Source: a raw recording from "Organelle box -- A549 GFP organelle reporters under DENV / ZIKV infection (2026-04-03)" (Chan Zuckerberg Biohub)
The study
Live A549 human lung adenocarcinoma cells, each well carrying one GFP-tagged organelle marker, were imaged in 3D every 6 h on a spinning-disk confocal in two uninfected wells, one Dengue-infected well and one Zika-infected well per marker.

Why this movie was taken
It is one of 17 uninfected control fields for this marker (wells A6 and B6; this one is B6), for comparison with 9 Dengue and 9 Zika fields. It was not chosen for what it shows and may be uneventful. Left: GFP-tagged MAP1LC3B, a marker for autophagosomes, as a maximum projection that may not span the whole cell depth; gamma 0.7, fixed contrast, brightest parts can saturate. Right: label-free phase of the same field, one plane. No nuclear, membrane or infection channel is shown. There are only 4 frames, at 0, 6, 12 and 18 h after the first; cells can move, divide or detach unseen between them. Filming of the experiment began a few hours after virus was added to the infected wells. 0.352 µm per pixel. Bleaching, drift and focus are uncorrected; fields of one well may overlap.

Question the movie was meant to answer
Without virus, how are the MAP1LC3B signal and the cells' number, shape and arrangement distributed, and do they change over 18 h?

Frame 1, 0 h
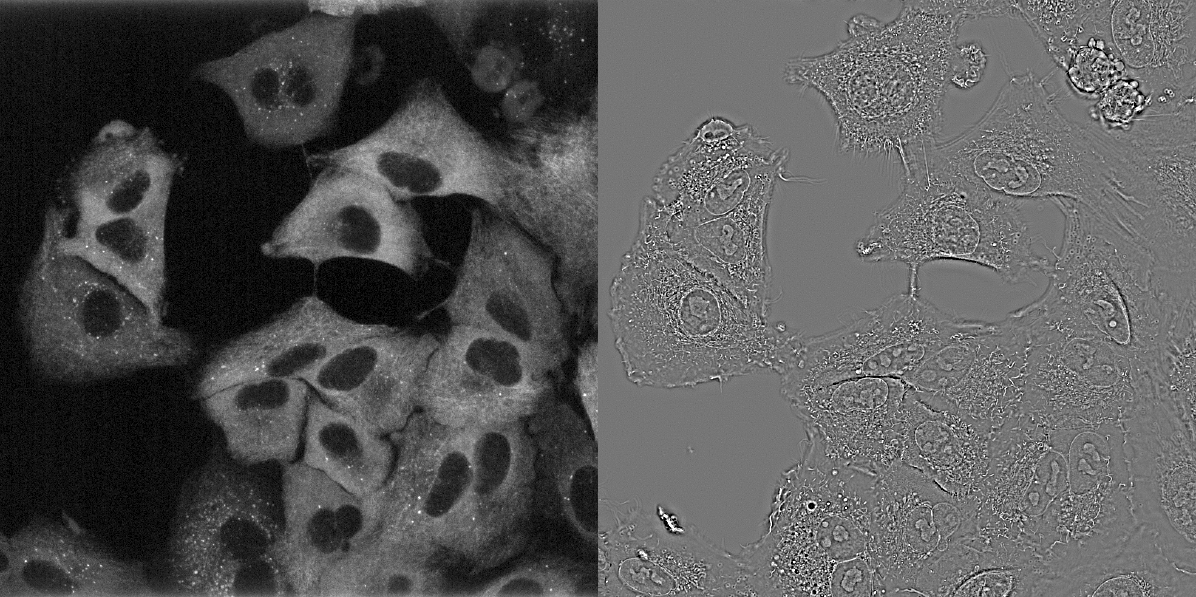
These A549 lung epithelial cells carry most of their LC3B as a dissolved cytosolic pool, with only a minority gathered on membranes, the pattern expected of low basal autophagy. In other work, cells conjugate LC3B to phosphatidylethanolamine on growing autophagosomes, which engulf cytoplasm and fuse with lysosomes. A punctum therefore marks an LC3B-coated structure, but puncta number reflects both formation and clearance, and acid quenches GFP after fusion. Dengue and Zika viruses remodel ER membranes and interfere with autophagy, so this uninfected field shows how much cells vary without virus.

Here the GFP-LC3B haze fills the cytoplasm and is weaker in the nuclei, while most cells hold few puncta. Autophagic state differs between neighbours: a dim cell at the lower edge of the main sheet carries many puncta and looks granular in phase, and the upper cell clusters them around and between two nuclear profiles, so it is probably binucleate or has a lobed nucleus. One nucleus in the lower sheet is already lobed, with a small satellite body. Diffuse brightness also varies, probably through expression level and cell thickness.

The cells are well spread in a subconfluent sheet that covers about 60% of the field. A small three-cell group stands almost apart, joined to the sheet only by a thin, faint lamella. Thin strands span the cell-free gaps, perhaps retraction fibres or remnants of division. Two rounded, coarsely granular bodies, and a smaller one beside the upper cell, are probably dying cells or their remains. No cell is clearly in mitosis.

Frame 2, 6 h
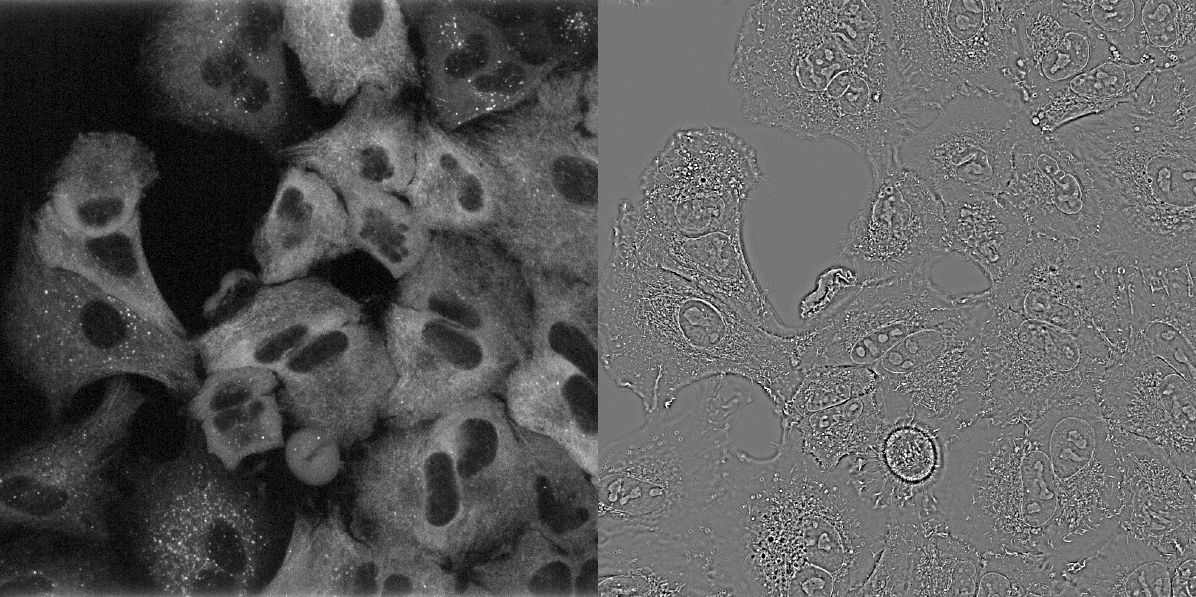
The epithelial sheet is closing its gaps through spreading and probably division, while basal autophagy stays low. Where two strongly expressing cells bordered the central gap, four smaller cells now sit together, so both probably divided unseen. Below the gap, a cell that held one oval nucleus is replaced by two lobed nuclei with a boundary between them, probably a third division. Such nuclei fit recent reassembly after mitosis; one near the gap is broken into several lobes with small satellite bodies, suggesting missegregated chromosomes, though early apoptosis is possible. Beside the new pair, a neighbour has rounded into a sphere about 19 µm across, with a smooth refractile rim and fine fibres still tethering it. LC3B is spread evenly through it except for a narrow midline band about 10 µm long, most likely the chromosome plate of metaphase seen edge-on.

The small group, linked to the sheet at 0 h only by a thin lamella, now meets it along a broader contact. The granular bodies are gone, probably detached, and a curled, dim body lies at the gap's edge, perhaps dying or shed material.

Most LC3B remains cytosolic. The dim, puncta-rich cell at the lower edge still has many puncta beside its nucleus, where phase shows dense vesicles, so its high LC3B load persists without virus. A second dim cell, with two nuclei, now occupies the upper sheet across from the bright cell and carries large puncta beside both nuclei. Whether such loads reflect fast formation or slow clearance remains open.

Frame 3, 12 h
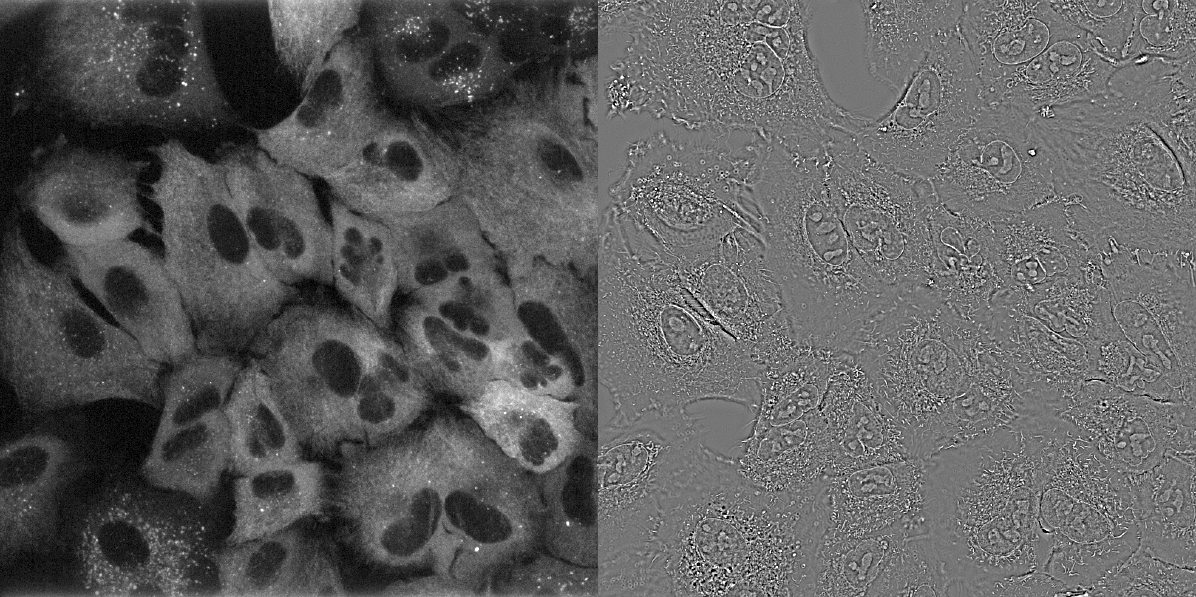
The epithelial sheet has nearly closed its central gap as two spread, moderately expressing cells move into it. One is probably the lobed-nucleus cell that stood at the gap's edge at 6 h; the other, with large nucleoli in a row, resembles a cell that lay below the gap. Thin processes link this advancing front to the former outlying group, as cells make or lose contacts while moving. The curled body is gone.

The rounded cell has also gone; small spread cells occupy its place, so it probably completed mitosis unseen. The cell with a fragmented nucleus appears to survive, flat and evenly filled with LC3B, with its nucleus in separate rounded pieces. That weakens apoptosis and favours missegregated chromosomes forming micronuclei. Several cells to the right now have similar lobed nuclei, perhaps after faulty divisions, though the cause is unknown.

Cytosolic LC3B still dominates. Puncta remain abundant in the dim lower cell and have roughly doubled in the upper cell that clustered them between its nuclei at 0 h. The bright cell directly across the upper gap has few, but the dim two-nucleus cell beyond it keeps dense, bright clusters beside its nuclei. The cells of the outlying group have meanwhile lost most of their bright puncta while their haze has not fallen. Autophagic state thus shifts in opposite directions between cells without virus, though focus could contribute.

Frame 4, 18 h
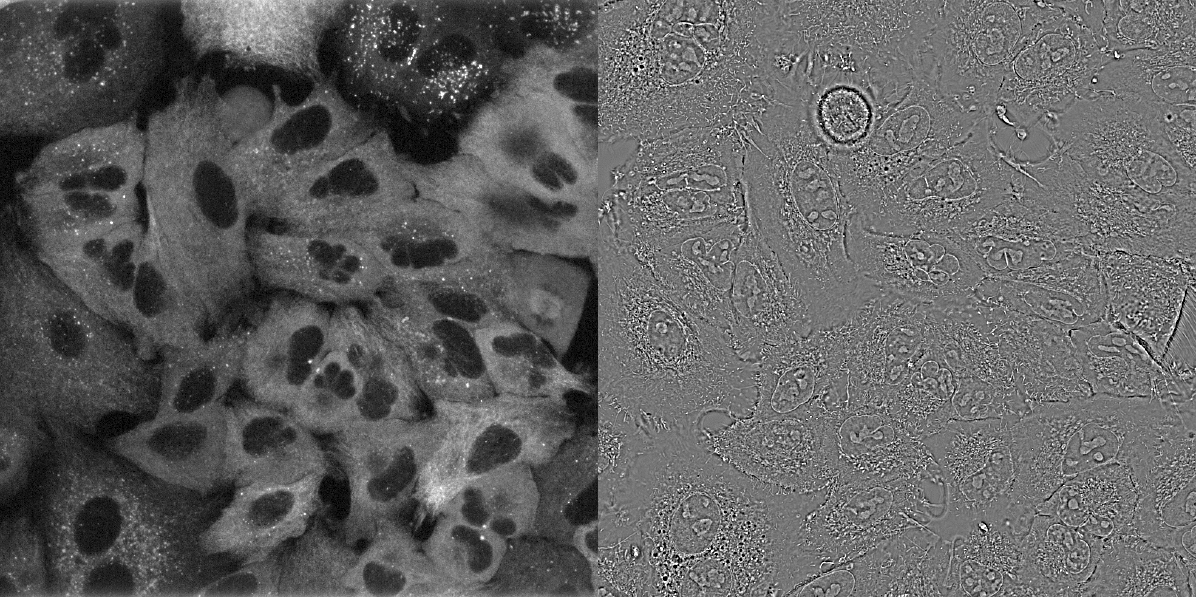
The sheet keeps rearranging and probably proliferating until cells cover about 90% of the field, while its LC3B stays mainly cytosolic. On the left, the domed cell with an indistinct nucleus at 12 h has been replaced by a flat area holding two parallel lobed nuclei and another lobed cluster, so it probably divided unseen, perhaps without complete cytokinesis. Lobed and fragmented nuclei now occur in many spread cells. Faulty divisions that cells survive could produce them, but other uninfected fields hold many such nuclei from their first frame, so they are largely a standing trait of these cells.

At the upper gap, a cell has rounded into a refractile sphere about 20 µm across, evenly filled with LC3B and lacking a distinct nucleus. Its size, smooth rim and internal texture match the mitotic cell seen at 6 h and not the blebbed granular bodies of 0 h, so it is probably in mitosis, although no chromosome plate is visible. It may be the lobed-nucleus cell missing from nearby. At the right, an angular cell with taut, refractile edges also lacks a clear nucleus, and its LC3B is brightest at the centre; it may be retracting, dying or respreading after division.

Autophagic state continues to diverge. In the dim two-nucleus cell of the upper sheet, puncta have doubled in number and brightened, while puncta reappear around the left lobed nuclei and weaken somewhat in the upper left cell. The dim lower cell remains vesicle-rich, with slightly fainter puncta. Altered formation, clearance or focus could explain these shifts, so puncta-rich cells alone would not indicate infection.

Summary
LC3B cycles between a cytosolic pool and autophagosome membranes, where cells attach it to lipid; known work shows that fusion with lysosomes then clears these structures. Throughout 0-18 h, most cells kept LC3B mainly cytosolic with few puncta, consistent with low basal autophagy, although snapshots cannot measure flux.

At 0 h the epithelial cells formed a gapped sheet with a small group joined to it only by a thin lamella. By 6 h smaller cells had replaced the two at the central gap and one below it, another had rounded up with a probable metaphase plate, and the group's contact with the sheet had broadened. By 12 h small spread cells occupied the rounded cell's place and the central gap had nearly closed. By 18 h the sheet was more crowded and another cell had rounded, probably for mitosis. Spreading, migration and probably division filled the space, while the granular bodies and a curled body disappeared. Lobed or fragmented nuclei became common from 6 h. A few dim cells carried many puncta: the lower one at every time, and a two-nucleus cell in the upper sheet from 6 h, most strongly at 18 h.

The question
This movie answers partly. All four frames show a diffuse cytoplasmic LC3B signal, weaker in nuclei, with haze brightness and puncta number varying between neighbours. The median haze of the covered area hardly changes over 18 h. Detected puncta per covered area stay near 70 per 10,000 µm² until 12 h and reach about 97 at 18 h, but that rise comes mostly from the upper puncta-rich region; elsewhere the density stays at 60-72. Individual cells diverge, most clearly at 12 and 18 h. Nuclear profiles rise from roughly twenty to over thirty, though lobed nuclei and movement across the borders make this a poor count of cells. Cell cover grows from about 59% to 75%, 83% and 90%, turning a gapped sheet into a nearly continuous, crowded one with many smaller cells. Another uninfected field of this well has roughly 1.5-2 times this puncta density, and one in the other well is also higher, so one field cannot give the population distribution. Divisions fell between frames, and focus and bleaching are uncorrected.

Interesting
1. Lobed and multipart nuclei are few here at 0 h but common by 12-18 h. Uninfected fields from both wells already contain them in their first frame, many in one field, so light damage during filming is unlikely to be the main cause; an unstable A549 line that missegregates chromosomes is likelier, and lobing without faulty mitosis is also possible. Confidence is high in the increase here, low in the cause. Image a DNA label every few minutes, with unilluminated and parental controls.

2. The puncta-rich cells have dim cytosolic LC3B, and the lower one is full of vesicles in phase. They may convert more LC3B to its membrane form, clear it slowly, or simply express less. In other work A549 cells can form lamellar bodies, both in long-term culture and when given ABCA3 [PMC7846596], so these vesicles could be those or lysosomes. Confidence is moderate. Test with bafilomycin, tandem-tagged LC3B, and LAMP1 and ABCA3 staining.

3. LC3B stays weak in nuclei, at about 0.15-0.35 of the cytosolic haze, although in COS-7 cells EGFP-LC3 is enriched in nuclei about 1.8-fold and blocking CRM1 export does not change this [PMC2843706]. Cytosolic binding, slow entry of LC3B in large complexes, fusion design or expression level could explain the difference; export in A549 cells is untested. Confidence is high in the pattern, low in the mechanism. Test with photobleaching, export inhibition and endogenous LC3B staining.

